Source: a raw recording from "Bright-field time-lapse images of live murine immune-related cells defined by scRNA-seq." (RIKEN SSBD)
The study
The depositors filmed single live mouse cells, then isolated each with an automated cell picker and profiled it by single-cell RNA sequencing, which gave its type. One set covers three cell lines (T cell, leukemia, hematopoietic progenitor); the other covers primary blood CD4+ T, CD8+ T and B cells.

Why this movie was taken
It is one of many recordings pairing a cell's appearance over time with its sequenced type; it was not chosen for any event. This cell was typed as the leukemia line; the three lines were imaged as a mixture (inferred from the file name). No treatment, stimulus or control is recorded; medium, temperature and substrate are unknown. Greyscale transmitted light, 20x objective, one focal plane, no fluorescent marker: brightness is optical contrast and depends on focus. 30 frames, 1 min apart, 0 to 29 min. The field is 32 x 32 µm, enlarged 4x from 100 x 100 px (0.08 µm per pixel as shown), with fixed contrast and no frames averaged or dropped. The crop appears re-centred on the cell in each frame (inferred), so travel across the dish cannot be read, and debris or neighbours may shift with the crop.

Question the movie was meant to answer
What do the shape, outline and internal texture of this cell look like over 29 min, and do they change?

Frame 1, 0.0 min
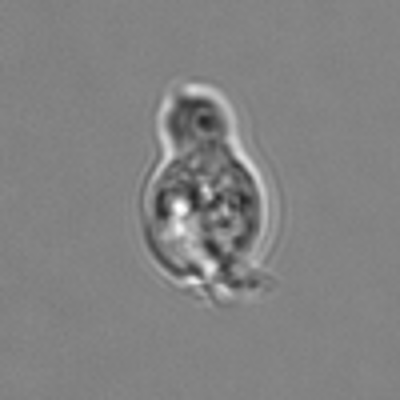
This is a single mouse leukemia-line cell, a blood-lineage cell grown in culture. Its shape is set by an actomyosin cortex under the plasma membrane, which encloses a large nucleus and cytoplasm packed with organelles. In related leukocytes, an evenly tensed cortex keeps the cell round. Local actin assembly pushes out a pseudopod, weakened membrane-cortex attachment lets pressure inflate a bleb, and myosin contraction draws in a rear tail, or uropod. With no stimulus recorded, the movie probes how this cell's outline and contents behave unprompted, to set beside its sequenced type.

The cell is already polarized rather than round. Its body, about 10 µm wide, carries a smooth lobe about 5 µm across, joined by a broad neck, while the opposite end bears a small, ragged tuft of projections. The body holds coarse granules and a strongly refractile inclusion, probably vesicles, vacuoles or lipid; the nucleus cannot be told apart from them. The lobe is much less granular, apart from one round dark inclusion, as if organelles are largely excluded from it.

That arrangement suggests a protrusive front and a uropod-like rear, but one frame cannot say which end is which. A large bleb, an attached smaller cell, or adherent debris at the ragged end remain possible. The unbroken outline argues against gross lysis, though not against early stress.

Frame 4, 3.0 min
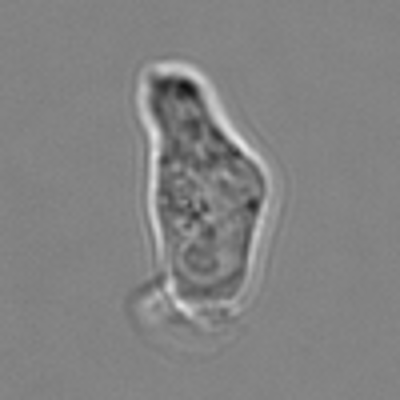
The cell is crawling with its ragged end in front. Measured against the faint fixed texture of the background, the body advances about 9 µm toward that end in 3 min, and the tip of the opposite lobe follows by about 7 µm. The front tuft lengthens into folds at 1 min, becomes a curved sheet by 2 min, and by 3 min is a thin, granule-free veil reaching about 4 µm past the body. Such rapid remodelling fits ruffling lamellipodia, probably built by branched actin assembly, and makes inert debris unlikely.

The lobe trails throughout, so it is probably a uropod. Its neck widens into a taper as the body bulges sideways at 1 min, rounds at 2 min and elongates to about 20 µm by 3 min. Cortical myosin squeezing cytoplasm along the axis could do this, as could renewed grip on the substrate near the front.

The bright inclusion fades as the body slims, so it was perhaps partly a focus effect. A rounded profile now visible near the veil could be nucleus or vacuole.

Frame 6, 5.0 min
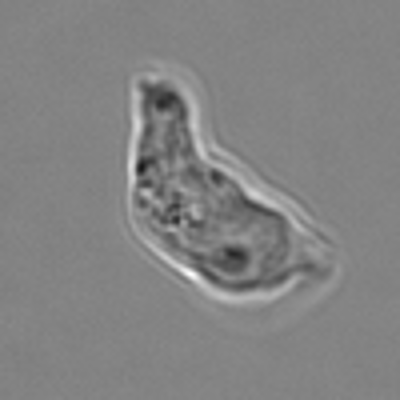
The cell steers and then lunges in the new direction. Between 3 and 4 min it advances only about 2 µm, while the folded veil on one flank of the front is lost and a faint sheet appears on the opposite flank. By 5 min the body has surged about 8 µm and the front half has turned sharply toward the new side, ending in a pleated tip with a broad, thin veil about 3 µm deep. Actin assembly has probably shifted across the leading edge, with the old ruffle retracting or folding back; uneven adhesion could also bend the body.

The tail tip follows by about 7 µm in the same minute and swings much less than the front, so the cell bends more than it rotates. The lobe narrows to a distinct neck at 4 min and stays slender, which strengthens the uropod reading and suggests myosin contraction at the rear.

Granules remain clustered between it and a smooth forward zone about 8 µm across. That zone is probably the nucleus, so the rounded profile I called nucleus or vacuole, now dark, may instead be a large nucleolus, though focus affects its contrast. Nucleus ahead of organelles is typical of amoeboid leukocytes in open surroundings [PMC12307229].

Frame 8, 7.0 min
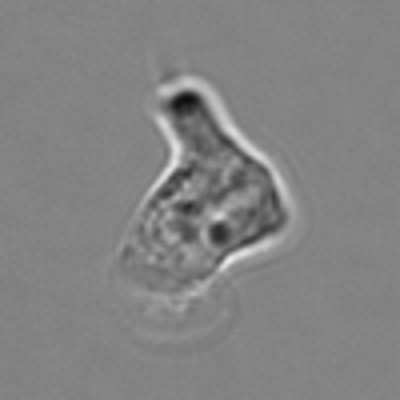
The cell surges once more along its bent axis, then abandons that front for another. By 6 min the body and tail tip have both advanced about 6 µm, and the leading end is a ragged, refractile tip beside a bright rounded zone about 5 µm wide; this part may have lifted off the substrate, swelled as a bleb or left focus. By 7 min that tip has been withdrawn, leaving a blunt, smooth-edged corner, and the opposite flank has spread into a thin veil about 5 µm deep. The body shifts about 2.5 µm toward the new front while the tail tip hardly moves. Actin assembly has probably died down at the first site and taken over at the second, as competing protrusions do in other amoeboid leukocytes.

The rear lobe narrows to a rod about 4 µm wide at 6 min, then looks shorter as its base widens into the body; with its tip nearly stationary, this is not rear retraction. Faint strands beyond its tip, on ground the tail has just crossed, may be retraction fibres.

Granules now reach close to the new front, so my nucleus-first order no longer clearly holds; the sharply rimmed dark body could be a vacuole rather than a nucleolus.

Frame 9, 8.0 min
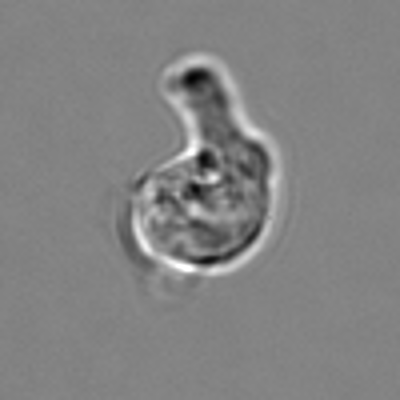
The cell withdraws its new front within a minute and rounds up its body while keeping its tail, and it advances less than 2 µm. The veil, about 5 µm deep at 7 min, has shrunk to a faint remnant, with a narrow crescent along the adjoining flank. The blunt corner has been absorbed into a smooth contour about 11 µm across. Actin assembly at the edge has probably stalled while the cortex, under myosin tension, pulls the body round; loss of substrate grip would look similar, and a veil lifted out of focus could seem to vanish.

The rod-like rear is again set off by a sharp neck and is about 6 to 7 µm long, so the widening of its base at 7 min was temporary. Its survival shows that rounding is regional, with polarity partly retained.

Granules are rearranged throughout the body. A dark inclusion now sits at the neck; if it is the one seen near the front at 7 min, it moved several micrometres rearward, favouring a mobile vacuole over a nucleolus, but its identity is uncertain.

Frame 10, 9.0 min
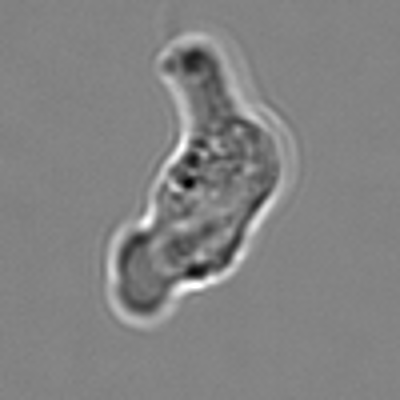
The cell ends its brief rounding by pushing out a new front, from the flank where the faint remnant of veil and crescent had persisted. In place of a thin veil there is now a blunt, smooth lobe about 5 µm wide and almost free of granules, reaching about 6 µm beyond the former front edge, and the whole cell has lengthened from about 17 to 23 µm. Cortical contraction may have driven cytoplasm through a weak site as a bleb, which would explain the smooth outline and the lack of organelles. A thick actin-filled pseudopod is also possible, and one frame per minute cannot separate them.

The body slims as the lobe grows, consistent with squeezing along the axis. The tail keeps its width and orientation and its tip creeps forward only about 1.5 µm, so the front is remade ahead of a slowly following rear. A faint strand off its tip could again be a retraction fibre.

Dark inclusions line the flank just ahead of the tail, while a smoother zone lies nearer the front. This partly restores the nucleus-first order I doubted, although sharper focus may contribute.

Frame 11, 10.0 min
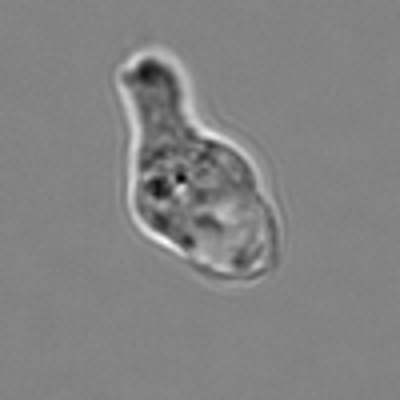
The cell abandons the lobe it pushed out a minute ago and spreads a broad, flat front from the opposite side of the same end, so it steers again. The lobe is truly withdrawn, since the ground it covered is vacated, while the body shifts about 3 µm, mostly toward the new front. The flank that was thick and dark-edged now ends in a low front about 7 µm wide, with a fine rim in place of the bright halo, as expected of a thin, spread edge. Actin assembly has probably taken over there while the cortex reabsorbed the lobe. Loss within a minute suits a bleb, but a retracted pseudopod would look the same, so the lobe I called the new front was only a brief trial.

The cell shortens from about 23 to 20 µm and its body broadens, partly because the tail tip closes up by about 2.6 µm. The tail keeps its width and its dark, nubbed tip. Dark inclusions sit between the tail and the smooth forward zone, which could be nucleus or simply flattened cytoplasm.

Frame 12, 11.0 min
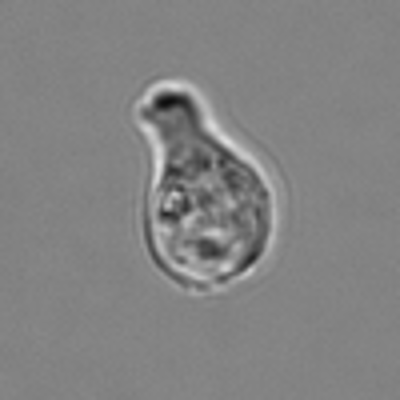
The cell brings up its rear and rounds its front, compacting from about 20 to 16 µm while staying polarized. The tail tip advances more than 3 µm over the substrate while the foremost edge gains only about 1 µm, so the rear is really catching up. The rod-like tail shortens from about 6 to 4 µm at nearly constant width, and its neck opens into a sloping shoulder that merges with the body. The nubbed tip persists, so the tail seems to be absorbed from its base. Myosin contraction at the rear probably drives this and could push its cytoplasm forward, although release of rear adhesion alone would also let the tail follow.

At the other end, the angular front becomes a smooth, broad arc, and its fine rim now extends onto the flank that had a bright halo. The edge has probably flattened more evenly there, with no single site of protrusion dominating.

Granular texture now reaches across much of the formerly smooth forward zone, which weakens my reading of it as nucleus and favours temporarily flattened or granule-poor cytoplasm.

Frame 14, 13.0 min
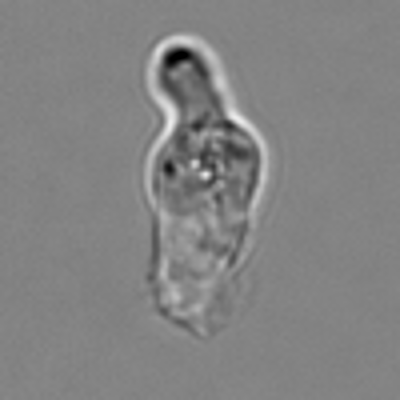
The cell resolves a contest between two fronts. By 12 min the rounded front has split into a tapered arm along the cell axis, reaching nearly 10 µm beyond the former edge and ending in a dark, fold-like tip, and a broad wedge thrust out sideways. By 13 min the wedge is gone into a rounded flank, while the axial arm has become a low sheet about 7 µm wide, with a pleated edge and a faint veil on one side. Actin assembly probably ran at both sites until one prevailed, perhaps through better adhesion or competition for membrane tension and actin regulators, as in other amoeboid cells.

The front has lost its bright halo while the body keeps it, suggesting a thick rear and a thin, spread front. Granules and two refractile inclusions stay mostly in the thick part.

The tail is again about 6 µm long and the cell about 23 µm, because the body has pulled ahead by about 7.5 µm while the tail tip followed by about 6 µm. The tail's side nub has gone, but its dark cap persists.

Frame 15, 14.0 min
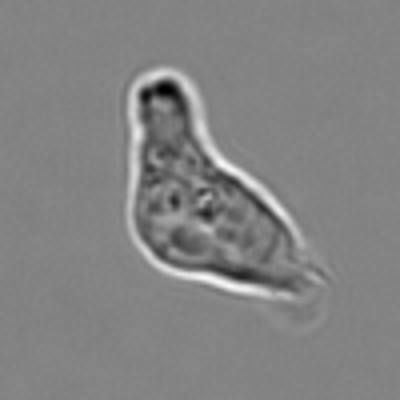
The cell abandons its axial sheet within a minute and turns its front by about 60° toward the flank where a faint veil lay at 13 min, so that axial win was only temporary. The new front tapers to a narrow tip with fine, fold-like strands and a thin, rounded veil about 3 µm deep. Actin assembly has probably shifted along the edge toward that flank, while the old sheet was drawn in and its ground vacated. The bright halo now runs along most of both flanks, suggesting that the spread front has thickened again as the cortex pulled it together, though a focus shift could add to this.

The tail keeps its width, and its dark cap now shows a second small dark spot at one corner. Its tip advances little more than 1 µm and turns only slightly, so the cell mostly bends. Its neck opens into a straight flank on one side, and granules now crowd its base, consistent with cytoplasm being redistributed as the body turns. A smooth oval about 3 µm across appears at the bend, perhaps a vacuole.

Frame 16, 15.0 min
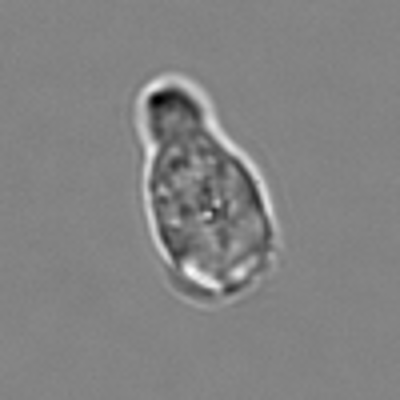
The cell pulls in its sideways tip within a minute and re-forms a front roughly in line with its tail, so the turn at 14 min did not hold. It shortens from about 24 to 18 µm as the bent body straightens into an oval about 9 µm wide. Both ends contribute: the sideways tip is withdrawn, leaving ragged material on that flank, and the tail tip advances about 3.4 µm while the foremost edge gains only about 1 µm. Cortical contraction probably does both, perhaps after weak adhesion at the tip. A thin crescent about 2 µm deep now caps the front, suggesting that actin assembly has spread around the edge. Two bright bands behind it probably mark the step from thick body to thin sheet, where the halo is interrupted, though an upturned ruffle could look similar.

The tail keeps its dark cap and about 4 µm width, and its neck is pinched again on the flank that had straightened, so that opening was temporary. Granules fill the rear and middle of the body, leaving a smoother zone behind the front. The smooth oval is no longer recognizable, so it may have been a brief fold or focus effect rather than a lasting vacuole.

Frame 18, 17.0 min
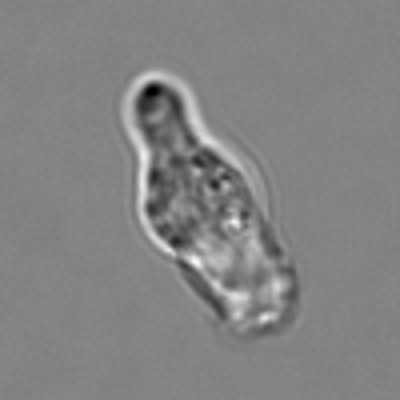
The cell turns a narrow trial protrusion into a broad front and stretches out again. At 16 min a dark, fold-like spike about 5 µm long projects from the ragged flank, while the crescent beside it has given way to a smooth contour. By 17 min the spike is replaced by a pale front about 7 µm wide, with bright pleats inside and a thin dark strip along one flank. Actin assembly probably spread sideways from the spike, or a folded sheet opened out and flattened. My 15 min reading of that ragged material as remains of retraction now looks incomplete, since the next protrusion grew near there.

The cell lengthens from about 18 to 23, then 22 µm, and the tail from about 4 to 6 µm. The body moves forward about 7 µm in these two minutes and the tail tip about 5 µm, so the tail is drawn out behind a faster body rather than slipping back. Granules stay behind the new front, as if excluded from a thin, actin-rich sheet. Curved texture around the refractile inclusion at 16 min does not persist, so it identifies neither nucleus nor vacuole.

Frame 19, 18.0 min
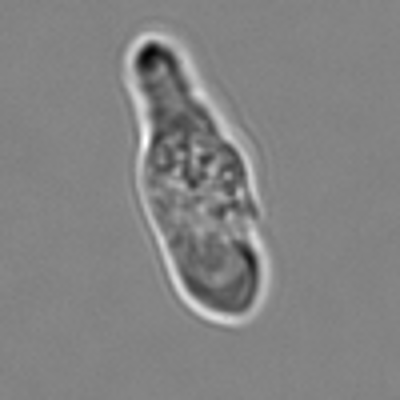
The cell advances quickly and turns its pleated front into a thick, blunt lobe. The body moves about 5 µm in this minute, and the leading edge by the same amount, so the granular body now stands where the pleated front was and the lobe lies on fresh ground ahead of it. The lobe is about 6 µm wide, smooth-edged and nearly granule-free, and a bright halo now runs around the tip where the spread front had lacked one. Cytoplasm has probably been pressed forward under cortical tension, inflating a bleb or filling an actin-rich pseudopod, though lifting of the front off the substrate or a focus shift could add to the halo. A pale arc inside the lobe could be the cortex left behind by a bleb, or just an optical edge. A small notch on one flank, close to where the old front lay, marks where lobe meets body.

The cell stays about 22 to 23 µm long, and the tail tip follows by about 3 µm. The tail keeps its dark cap, but its base widens into sloping shoulders. Granules gather in the rear half of the body, several looking ring-like, probably vesicles; the bright inclusion can no longer be singled out.

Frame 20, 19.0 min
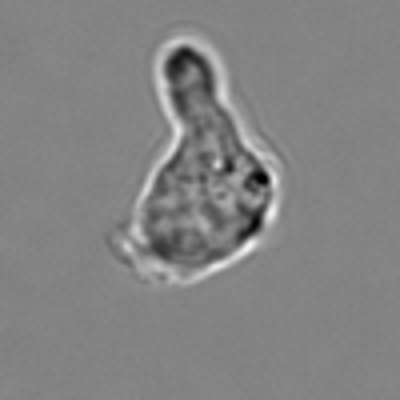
The cell surges forward and flows into its own lobe. In one minute the body advances more than 8 µm and the tail tip nearly 10 µm, while the leading edge gains about 5.5 µm, so the cell shortens from about 23 to 19 µm and swells from about 8 to 11 µm wide. The lobe has therefore not been pulled back: the place where it stood is now inside the broad body. A strongly contracting rear probably drove cytoplasm forward, although sudden loss of grip at the back would also let the tail catch up.

A ragged, thin veil about 2 µm deep now fringes one front corner, on the opposite flank from the earlier notch. It is probably a new actin-driven ruffle, although folds of the spread lobe remain possible.

The tail keeps its roughly 4 µm width and dark cap, and its neck is pinched again on one flank, so the sloping shoulders at 18 min were temporary.

Mottled texture now reaches nearly to the front, so granules or other contents have moved up with the body. A dark inclusion about 1.5 µm across stands out against one flank, perhaps a vesicle or lipid body brought into focus.

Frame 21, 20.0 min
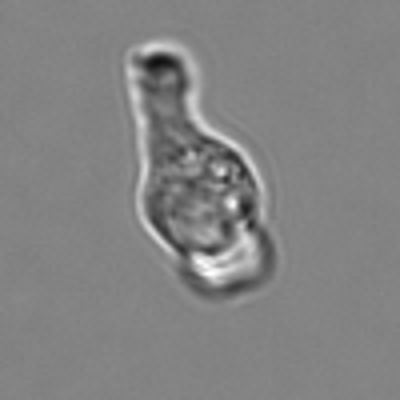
The cell keeps running, and its front moves off the ragged corner. Body, tail tip and leading edge all advance about 7 to 8 µm in this minute, so the whole cell is carried on to new ground and only a third of its area overlaps where it was. The ragged veil is gone, and a smooth-edged, granule-free apron about 7 µm wide and 4 µm deep now leads from the opposite corner.

The apron is strongly bright inside with a broad dark rim, the reverse of the haloed body and several times stronger than the faint veils seen earlier. It is therefore probably a front held at a different height from the body, such as a raised sheet or a low bleb, rather than a simple thin sheet. Actin assembly or pressure could have built it.

The body slims from about 11 to 9 µm as the cell lengthens to about 21 µm. The tail keeps its width and dark cap, but its neck straightens on one flank and pinches on the other, showing that the cell bends as it moves.

Granules and refractile inclusions cluster near the tail base and one flank. A smoother rounded zone behind the apron could be nucleus, though such zones have not lasted.

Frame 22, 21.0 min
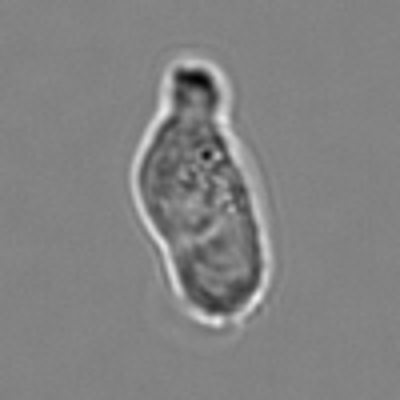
The cell advances behind a front that has become thick again, repeating the change of 17 to 18 min. The leading edge moves about 7 µm, the granular body has flowed over the ground the apron covered, and a blunt, nearly granule-free lobe about 6 µm wide now leads on fresh ground, edged by a halo that runs almost unbroken round the tip. Cortical tension probably presses cytoplasm forward, filling an actin-rich pseudopod or inflating a bleb. Because the apron seemed to lie at a different height, the front settling back into focus could also restore the halo.

A curved band separates the lobe from the granular body, perhaps a remnant of the old cortex or a fold.

The tail shortens from about 6 to 4 µm at constant width, its base merging into shoulders on both flanks, while overall length holds near 21 µm. Its tip moves forward about 5.5 µm against about 4 µm for the body, so the rear is catching up and its cytoplasm is probably transferred forward.

Granules stay in the rear half, and a sharp dark inclusion about 1 µm across, probably a vesicle or lipid droplet, appears near the tail base. The smooth zone I thought might be nucleus is no longer distinct.

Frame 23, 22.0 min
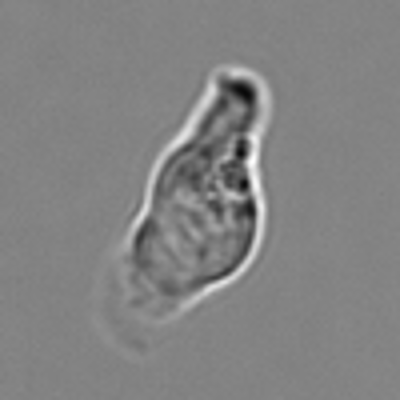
The cell makes its fastest move so far: body and tail tip both travel about 13 µm in one minute, so it now overlaps only a fifth of where it was. It carries a fresh veil about 4 to 5 µm deep at one front corner. The veil is granule-free and so thin that its outline barely shows, and the body's halo breaks where it begins. This fits renewed actin assembly at that corner; a faint out-of-focus bleb is less likely. Fast crawling is the simplest reading, but a weakly attached cell could also have slid or been nudged by fluid in this minute, and no neighbour is in view to test that.

The whole axis turns by roughly 25°, the tail tilting with the front, so the rear travels and turns with the cell instead of acting as a fixed pivot. The tail lengthens to about 5 to 6 µm even though its tip moves forward.

Granules and several dark inclusions crowd one flank near the tail base, with a ring-like cluster about 3 µm across, probably grouped vesicles. Oblique streaks cross the smoother forward zone, perhaps surface folds or nuclear contours.

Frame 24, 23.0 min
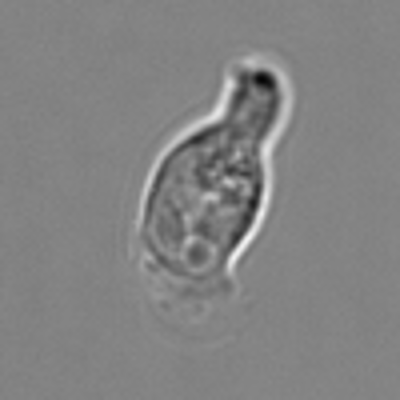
The cell keeps moving fast behind a broad veil. Body, tail tip and leading edge advance about 6 to 7 µm in this minute. The veil, which sat at one corner, now fans across the whole front, about 8 µm wide and 5 µm deep, with a very faint rim. Actin assembly has probably spread along the edge, and the small dark marks inside may be ruffles. Behind it, the thick body is a smooth oval about 9 µm wide that has moved up on to ground reached by the previous front. Cortical tension could keep it rounded while the sheet stays out, unlike at 8 min, when rounding and veil loss came together and the cell stalled.

The tail keeps its dark cap and length of roughly 5 to 6 µm, while its neck pinches on both flanks, again suggesting rear constriction.

A sharply ringed profile nearly 3 µm across appears just behind the veil. It could be a vacuole, perhaps a macropinosome formed by ruffle closure, or a nucleolus brought into focus. Granules remain near the tail base, but the ring-like cluster and black inclusions are no longer distinct, so rearrangement or a focus shift is likely.

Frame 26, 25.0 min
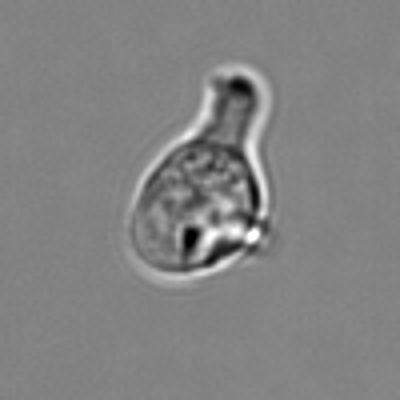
The cell slows as its broad front splits, then loses both parts and compacts. By 24 min the fan has given way to a triangular body with a pleated fold about 3 µm long at one corner and thin strands at the other. The edge between them is smooth and haloed, suggesting that protrusion stalled centrally while actin assembly or adhesion persisted at the corners. By 25 min both are gone and the body is rounded, about 10 µm wide, with overall length down from about 22 to 17 µm. In these two minutes the tail tip advances about 7.5 µm and the foremost edge less than 4 µm, so the rear again catches up, probably through cortical contraction.

Where the pleated fold stood, strongly refractile bands and a dark wedge appear. These are probably collapsed or upturned membrane folds, though attached debris cannot be excluded.

The tail stays about 5 µm long with little change in width, and a dark arc separates it from the granular body, as if granules are held out of it. The ringed profile moved about 4 µm toward one flank at 24 min, then becomes unrecognizable. This suggests a mobile vacuole, but a nucleolus in a turning nucleus remains possible.

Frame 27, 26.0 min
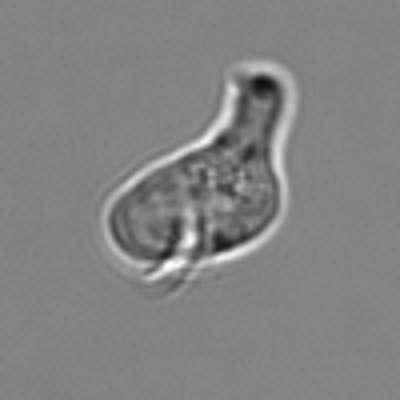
The cell ends its compaction by bulging sideways, while the folded membrane at its front begins to open again. The body's smooth side pushes out as a blunt, haloed lobe about 7 µm wide with few granules, and the body shifts about 2.7 µm, mostly toward it. Cortical tension has probably pressed cytoplasm into it, as a bleb or a thick pseudopod. Overall length rises only from about 17 to 19 µm, and the tail tip follows by about 2 µm, so this is slow progress with mostly sideways redistribution.

The refractile bands have left their corner, which is now smooth, and a narrower bright fold with dark sides sits about 5 µm along the front edge, running into thin strands and a veil about 2 µm deep. This change of form favours membrane folds over attached debris, and suggests actin assembly restarting there, though a fold simply sliding over the surface is possible.

The tail keeps its length, width and dark cap. The dark arc at its base is gone, and two dark inclusions, probably vesicles, lie at the neck, so any barrier to granules there was temporary or optical.

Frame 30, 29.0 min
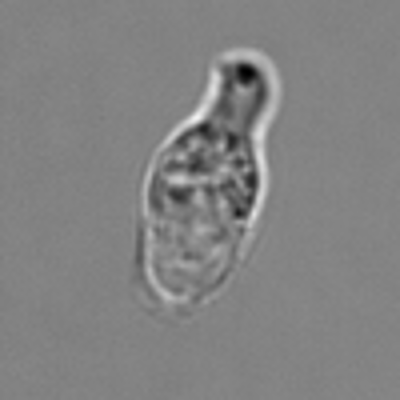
The cell resolves another contest between two corners and ends the movie stretched along its tail axis. By 27 min the side lobe has drawn in and the body is a triangle with a straight, haloed front about 12 µm wide, ragged at one corner and smooth at the other. By 28 min the smooth corner has retracted, while a faint veil about 3.5 µm deep fans from near the ragged one, probably where actin assembly prevailed. The cell almost stops during this contest, the body moving only about 2 µm in two minutes. The central fold was gone by 27 min, so the restart I inferred there was brief at best.

By 29 min the body has advanced another 4 µm and the cell is about 20 µm long, with a pale, granule-poor front on fresh ground and only a narrow veil. Cytoplasm has probably followed the veil forward, as at 18 and 21 min. Granules pack the rear half of the body, though their coarser look may partly reflect focus.

The tail's neck opens at 28 min, then pinches again. Over 29 min the front was repeatedly rebuilt while the dark-capped tail persisted and trailed the cell for about 100 µm, so polarity outlasted every individual protrusion.

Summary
This leukemia-line cell migrates like a polarized amoeboid leukocyte, with a changeable front and a persistent trailing rear. Judged against the faint fixed texture of the background, it travels about 104 µm in 29 min, nearly straight, at about 4 µm/min, with the veil-bearing end leading. The tail tip moves forward in every interval. Actin assembly probably spreads the thin veils, while cortical myosin tension withdraws failed fronts, presses cytoplasm forward and brings up the rear; neither protein is visible here.

By 3 min the ragged end had opened into a leading veil. The cell lunged and turned at 4 to 6 min, then slowed to about 1.5 µm/min from 6 to 11 min while fronts came and went on alternate flanks. Two fronts competed at 12 to 13 min and the cell turned sharply at 14. From 18 to 23 min it ran at about 8 µm/min, covering some 39 µm, with one step of about 13 µm at 21 to 22 min. It slowed again from 24 to 28 min as the front split between corners, then stretched forward. At 11, 15 and 25 min it compacted because the tail tip advanced about 3 µm while the front gained 1 µm or less. Granules lay mostly behind the newest protrusion.

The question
The cell is elongated, about 16 to 24 µm long, with a granular body, a largely granule-poor tail and a front that alternates between veil, fold and blunt lobe. Shape and outline change nearly every minute, while tail-to-front polarity persists from 0 to 29 min. Texture also changes, but focus confounds it.

The movie answers clearly for shape and outline (compare 0, 9, 15, 21 and 29 min) and partly for internal texture, since no nucleus or inclusion could be followed with confidence. The unbroken outline gives no sign of lysis. The direction and amount of travel are clear; active crawling is the simplest cause, but some passive drift, especially in the fastest minute, cannot be excluded without a neighbour in view. One cell is not typical of its type: the views of three other leukemia-line cells shifted net by about 3, 22 and 41 µm over the same time.

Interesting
1. The tail outlasts every front and always trails, usually with a dark cap. It is very probably a uropod; in T cells a stable uropod needs microtubules and goes with persistent travel [PMC2808253]. Test: label myosin, ezrin and CD44, and disturb ROCK or microtubules while tracking turning.

2. The cell stretches, then its rear catches up, and its fronts alternate between faint veil, raised or pleated sheet, and haloed lobe. The lobes at 18, 21 and 29 min lie wholly ahead of the sheets they follow, so they are new ground, not sheets filled in place. The movement is clear; whether actin assembly or pressure leads is not, and height or focus adds to the contrast. In T cells, lowering Arp3 replaces lamellipodia with blebs [PMC7028084]. Test: image actin and membrane every few seconds in several focal planes, with Arp2/3 or myosin inhibitors.

3. Travel comes in bursts, and the slow spells (6 to 11 and 24 to 28 min) are times of competing or switching fronts. Indecision at the front may cost speed, but confidence is low because the cell also switched fronts while moving at 12 to 17 and 19 to 20 min. Test: relate speed to front number and angle in many cells, then bias one front with local activation.

